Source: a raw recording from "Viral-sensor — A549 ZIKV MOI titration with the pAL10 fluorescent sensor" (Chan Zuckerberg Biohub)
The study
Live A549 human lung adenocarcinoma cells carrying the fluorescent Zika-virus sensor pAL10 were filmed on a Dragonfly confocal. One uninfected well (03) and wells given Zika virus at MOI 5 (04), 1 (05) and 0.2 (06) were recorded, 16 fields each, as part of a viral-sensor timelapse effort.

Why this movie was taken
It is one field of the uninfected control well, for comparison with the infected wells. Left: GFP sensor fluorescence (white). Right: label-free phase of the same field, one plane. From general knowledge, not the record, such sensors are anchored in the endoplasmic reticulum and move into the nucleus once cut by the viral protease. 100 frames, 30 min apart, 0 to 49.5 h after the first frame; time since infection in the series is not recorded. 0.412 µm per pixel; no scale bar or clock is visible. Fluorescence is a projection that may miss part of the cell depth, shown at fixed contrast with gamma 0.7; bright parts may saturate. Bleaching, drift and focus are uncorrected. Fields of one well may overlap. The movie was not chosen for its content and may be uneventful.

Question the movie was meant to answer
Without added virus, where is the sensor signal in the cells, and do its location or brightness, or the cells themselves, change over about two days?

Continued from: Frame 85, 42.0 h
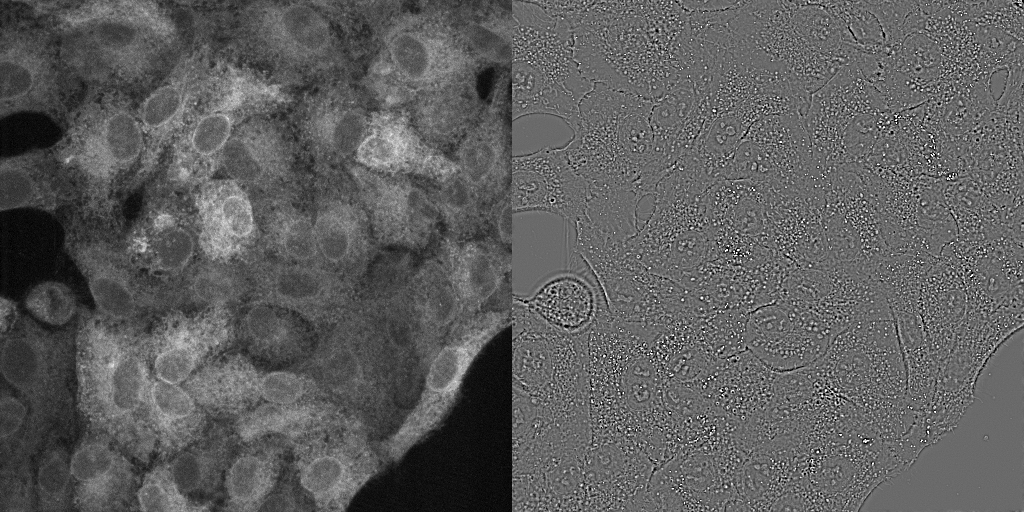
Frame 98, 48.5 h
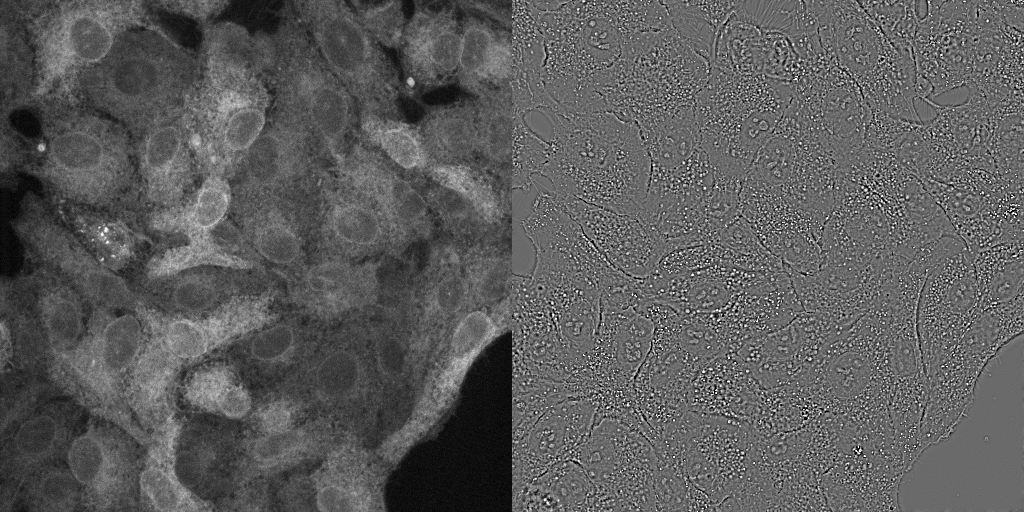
The uninfected cells are still dividing in a nearly closed sheet, while one cell reshapes its sensor deposits. The rounded left-hand cell splits into two bodies at 42.5 h, still joined by a thin bridge, and both are flat by 44.0 h. A dim cell right of centre is refractile with two granular masses at 43.0 h, probably dividing, and a dim lower-left cell rounds at 44.0 h and is two by 45.0 h. The large upper-right cell surrounds a dark centre with ER at 46.5 h, is two bodies by 47.0 h and shows two rimmed nuclei at 48.5 h. A lower central cell, spread at 46.5 h, is two compact bodies at 47.5 h, already respreading at 48.5 h.

The clumps give way to about a dozen juxtanuclear puncta by 45.0 h and roughly twice as many by 47.5 h, as the cell narrows. Breakup into vesicles, perhaps endolysosomal, now seems likelier than a static ER aggregate, but stress or engulfed debris remains possible. Its nucleus does not fill with sensor.

The larger left hole loses about two-thirds of its visible area between 42.5 and 48.5 h as neighbours advance, while the bare area beyond the lower-right margin loses only about 5%. Elsewhere sensor stays reticular with rimmed, darker nuclei, so two days of growth produce no evident virus-like relocation.

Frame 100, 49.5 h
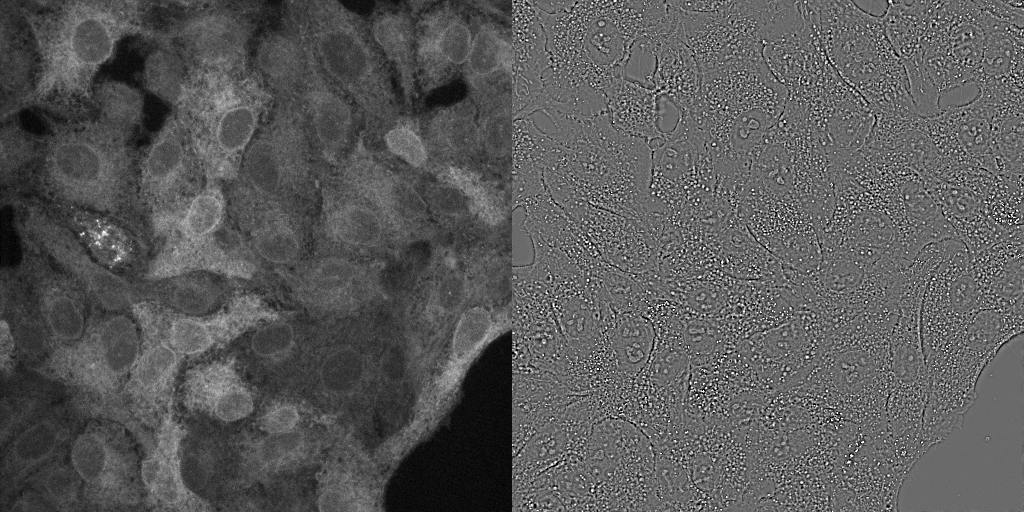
The uninfected cells are still cycling at the end of the recording. The large dim upper-left cell is spread around an intact-looking nucleus at 48.5 h. By 49.0 h it has rounded, with sensor-bearing ER enclosing a dark irregular centre, probably condensed chromosomes. Two compact bodies at 49.5 h are probably its daughters. Rounding and separation again fit within about an hour, and the withdrawn cell body leaves gaps that neighbours have not yet covered.

The punctate cell stays compact. Its deposits keep the intensity they had at 48.5 h but crowd into fewer separate spots across the nuclear region by 49.5 h. In this projection they could lie above or below the nucleus, so they do not show nuclear entry; vesicular accumulation under stress remains plausible, but its fate is unresolved.

The elongated bright cell at the right now appears as two bright parts, a compact nucleated body and a nucleus-free arm that stays in place, with the signal between them near the level of the surrounding sheet. The arm may have thinned, been overlapped by neighbours or separated. The body's nuclear region looks less dark, perhaps from overlying ER. Elsewhere sensor still rims darker nuclei, so this field shows rearrangement with division and isolated deposits, but no widespread virus-like relocation.

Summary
These uninfected A549 cells grow from separate islands, covering about 44% of the field in the first hours, into a nearly closed sheet covering about 92% at the end, while most keep the Zika sensor in a reticular, nuclear-rimming pattern expected of ER. In a published ER-anchored flavivirus reporter, protease cleavage lets the freed GFP enter nuclei (PMC12336820); no virus was added here. Marginal cells crawl into open substrate, and the lower islands meet from about 8.0–8.5 h. Contacts then form, stretch, break and re-form (16–30 h). Smooth-edged holes close as neighbours ruffle inward, probably aided by contractile actin; the central gap seals by 36.0 h and an upper hole by 39.5 h. Cells divide throughout, from 3.0–4.5 h to a probable division at 49.0–49.5 h. In mitosis the sensor surrounds a dark centre, probably chromosomes excluding ER, and rimmed nuclei return within about half an hour to an hour and a half in the clearest cases. Rounding, separation and early respreading can fit within an hour. One cell's juxtanuclear sensor clumps, which appear within half an hour at 42.0 h, become puncta by 45.0 h, brighten until about 48 h and persist to the end.

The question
Partly answered. Location is clear for most spread cells: sensor lies in reticular cytoplasm and around darker nuclei at 0.0, 18.5, 24.5, 36.5 and 49.5 h, with no widespread nuclear filling. Very bright, smooth, nucleus-sized bodies average under one per frame here and in two other control fields, but rise to about nine per frame by 25–30 h in one MOI 5 field. Mitosis reorganises the sensor briefly, compact cells can have less-dark nuclei, and one cell forms deposits (42.0–49.5 h). Brightness falls modestly: mean signal over cell-covered area drops about 23% between the first and last five hours, against 22% and 15% in two other fields of this well, with smaller frame-to-frame swings. Bleaching, focus, cell spreading, dilution by division and cell turnover in the field could each contribute. The cells plainly multiply, migrate and close gaps. One field cannot give a false-positive rate, nor can it alone show how the sensor responds to infection.

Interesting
1. One cell accumulates sensor puncta (42.0–49.5 h). This could be ER-phagy, endolysosomal storage, stress or engulfed debris. I am confident of the change, not its cause. LAMP1, LC3 and ER markers, a lysosomal inhibitor, a viability dye and z-stacks would distinguish these and show whether any deposits lie inside the nucleus.

2. The lower-right margin advances little beside a long, taut cell: its bare area shrinks about 17% from 36.0 to 49.5 h, while the other openings in the sheet together shrink about 60%. A contractile edge cable may restrain it; crowding or weak protrusion could also do so. Confidence is moderate for the behaviour, low for mechanism. Live actin and myosin imaging, laser cutting and local ROCK inhibition would test it.

3. Phase granules, concentrated in some cells at 0.0 h, are spread more evenly by 49.5 h; overall texture within cells dips midway and returns to about its starting level, so redistribution among cells is better supported than net accumulation. The granules may be lipid droplets or other vesicles: A549 cells held quiescent for weeks in another medium accumulate lipid bodies (PMC5085087), a much longer and different regime. Focus could contribute. Confidence is low to moderate. Neutral-lipid and lysosome dyes, with density and medium varied separately, would test this.

